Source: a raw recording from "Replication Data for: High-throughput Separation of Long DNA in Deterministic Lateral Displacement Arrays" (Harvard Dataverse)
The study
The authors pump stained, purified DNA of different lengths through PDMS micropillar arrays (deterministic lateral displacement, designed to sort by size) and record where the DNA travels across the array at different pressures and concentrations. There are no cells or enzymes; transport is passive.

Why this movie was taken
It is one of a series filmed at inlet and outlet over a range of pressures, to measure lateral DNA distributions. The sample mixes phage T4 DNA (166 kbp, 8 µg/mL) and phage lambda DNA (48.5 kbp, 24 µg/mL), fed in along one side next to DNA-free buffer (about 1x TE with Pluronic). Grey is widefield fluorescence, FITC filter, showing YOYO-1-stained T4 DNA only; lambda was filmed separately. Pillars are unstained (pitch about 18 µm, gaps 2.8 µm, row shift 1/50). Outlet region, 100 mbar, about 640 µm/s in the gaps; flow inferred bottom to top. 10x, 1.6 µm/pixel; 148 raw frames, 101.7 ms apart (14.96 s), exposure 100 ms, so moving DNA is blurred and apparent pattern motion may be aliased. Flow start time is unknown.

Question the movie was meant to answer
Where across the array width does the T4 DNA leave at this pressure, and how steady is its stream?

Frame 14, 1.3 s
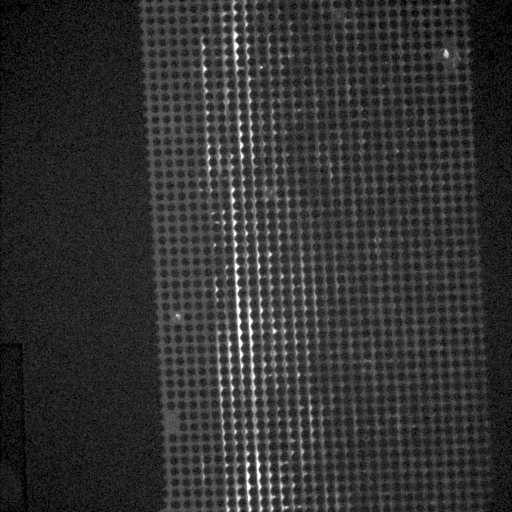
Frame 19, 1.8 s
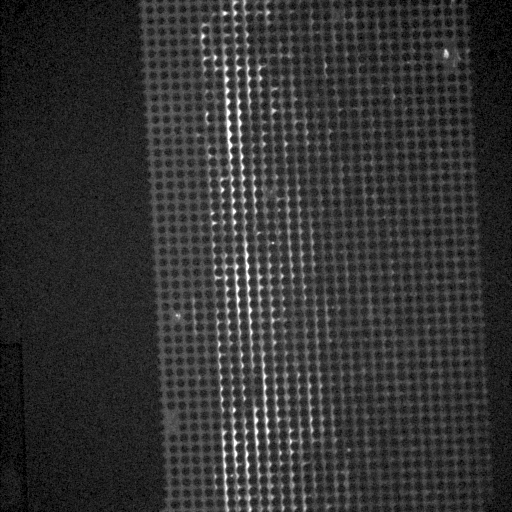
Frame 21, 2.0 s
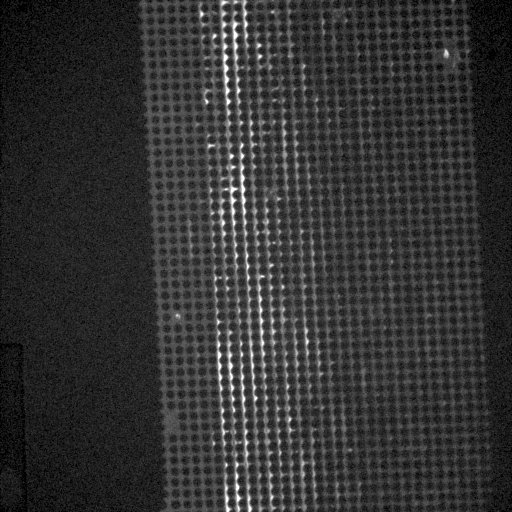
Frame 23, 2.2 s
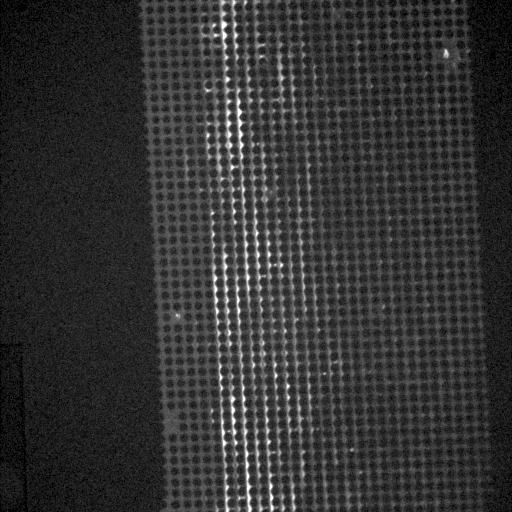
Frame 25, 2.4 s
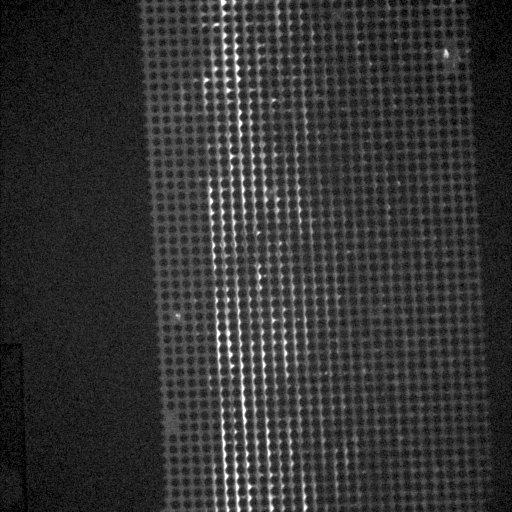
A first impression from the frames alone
Sawtooth passage: load and outward spread build slowly, then collapse abruptly. Seen: from about 0.9 to 3.3 s the T4 signal entering rises and the stream's outer edge creeps lane by lane toward the left wall. Within a few tenths of a second (about 3.3-3.7 s) the outer lanes then empty and the feed roughly halves. The same asymmetric sequence reaches the outlet about 1.3 s later, with loads still moving near flow speed. Inference: because load changes strongly while transport speed does not, a pressure fluctuation is a poor explanation and DNA concentration is probably what varies. A slow build-up with sudden release could come from DNA accumulating and breaking loose upstream, from a collective elastic instability of long coils, or from an irregular feed. Established: DNA waves in pillar arrays are reported at much higher total DNA concentration than here, so seeing a wave-like event at this dose would be notable. It occurs clearly once in 15 s.

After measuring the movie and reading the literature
DNA stream swells, then drops abruptly, once
Once in one 15-second recording, a stream of long DNA flowing through a field of tiny pillars became fuller and wider over about two and a half seconds and then lost about 40% of its DNA within roughly a third of a second, with no detectable change in how fast the DNA moved; the cause was not filmed.

What cannot be said comes first. This is one event in the only T4 movie, the inlet was not filmed with it, and no tracer was co-fed, so its cause is untested.

The event itself is in the pixels. T4 load rises from 297 to a plateau near 418 units, then drops to 242. The rise takes about 1 s, the plateau about 1.5 s and the fall about 0.3 s. The steepest fall is 2.3 times the steepest rise, which phase-randomised copies rarely match (p about 0.002, post hoc). The asymmetry holds in 8 of 8 raw bands without averaging and does not depend on display gamma. Splices, bleaching and clipping do not explain it.

Two details change the picture. The stream widens on both sides: outer lanes more than double and inner lanes rise by half, while the core changes 15%. And both flanks empty after the core; the most displaced lane lights up only as the rest collapses. It is a wide packet with a sharp, slanted rear, rather than an edge that creeps out and then empties.

The reader's case against pressure holds. Fine texture moves at 600-640 um/s under high load and 590-620 um/s later. What varies is DNA per length of stream.

Two measurements go against simple passive carriage. The collapse front fits slower than the core texture, 463 um/s overall and 467-571 in 5 of 5 lane groups, though noisy synthetic fits scatter too widely to decide. And my explanation of the slant failed: flank lanes really are slower, but their lag behind the core shrinks across the view (0.56 to 0.37 s) instead of growing.

It does not repeat as a sawtooth: 0 of 4 lambda movies. Those movies do show load steps, 4 rises and 5 falls of similar size, so unsteady load looks ordinary in these five recordings.

The paper partly anticipates it. It mentions instabilities in this same mixture's stream, with a 3 bar video, so unsteadiness at this dose is not new in itself. It checks ug/mL T4 stable at 630 um/s and unstable at 8.2-17 mm/s. A later paper from the group attributes low-flow streaks to sample concentration fluctuations and inlet focusing. What is left as new is one asymmetric load event in the T4 stream at about 640 um/s.

I favour an irregular feed (about 52%). Upstream accumulation and release (17%), an elastic instability (12%) and load-dependent speed (10%) are not excluded. Deciding needs minutes of recording, a simultaneous view of the inlet and co-fed beads.

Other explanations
1. Accumulation and breaking loose upstream (entanglement, a partly blocked pillar or inlet). For: gradual onset, abrupt end, widening on both flanks. Against: one event; a stored clump might be expected to leave as a fast-rise burst; no large aggregate noticed in the frames viewed. About 17%.
2. Collective elastic instability or early DNA wave. For: the authors report instabilities in this same mixture at 3 bar and waves at higher concentration. Against: no periodicity, no undulation of the core, one event, and the paper calls even 23 ug/mL T4 stable at 630 um/s. About 12%.
3. Load-dependent speed steepening the rear (kinematic wave). For: all lane-group fronts fit slower than the core texture and the direction of steepening matches. Against: texture speed is not lower at high load; the most loaded lanes are the fastest; the front-speed fit is unreliable with noise, and the low-pass speed is biased slow. About 10%.
4. Chance shape among ordinary load fluctuations: surrogate p about 0.001-0.002, but post hoc on one event. About 6%.
5. Pressure change in the array: disfavoured by constant texture speed. About 3%. A change in only the sample:buffer ratio is not excluded and is counted under feed.

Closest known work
Nearest: PMC9611613 (source, opened). Same: mixture, device type, and stream instabilities with concentration and lateral variation and a pulsing inlet. Differs: those are at mm/s and above, the detailed ones at C/C* >> 1, and 630 um/s is called stable. Left as new: one asymmetric load event in the T4 stream at about 640 um/s.
PMC10893274 (passages opened): same group, DNA waves at 400 ug/mL lambda, C/C* about 4. Its Figure 1 caption attributes vertical stripes at low flow to sample concentration fluctuations plus viscoelastic focusing in the inlet channels, close to the explanation favoured here. Differs: no DLD stream, much higher concentration.
PMC10603618 (passages opened): triangular pillars, 400 ug/mL lambda, wave onset at De about 100-200; cyclic waves, not a single sawtooth.
PMC6412290 (passages opened): 1% PEO centre stream; elastic energy stored in a contraction is released as random 'sweeping'. A loose analogy: different polymer, no pillars.
The group's earlier paper on the macroscopic DNA waves, cited by these, was searched for but not found or opened.

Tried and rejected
Frame repeats, splices, bleaching: none seen. Clipping as cause of the flat core: rejected with ceilings of 180 and 120. Co-moving averaging or gamma as cause of the asymmetry: rejected. Low-pass speed (400 um/s) as evidence of a wave: rejected, since synthetic data moving at 600 return about 440 noise-free. Front speed of 463 um/s: inconclusive. Slower flanks as the source of the slant: not supported, because the lag does not grow. Load-dependent texture speed: not seen. Sawtooth asymmetry in lambda: 0 of 4. Searches for accumulation-release, clogging bursts and inlet pulsing of long DNA gave no match.

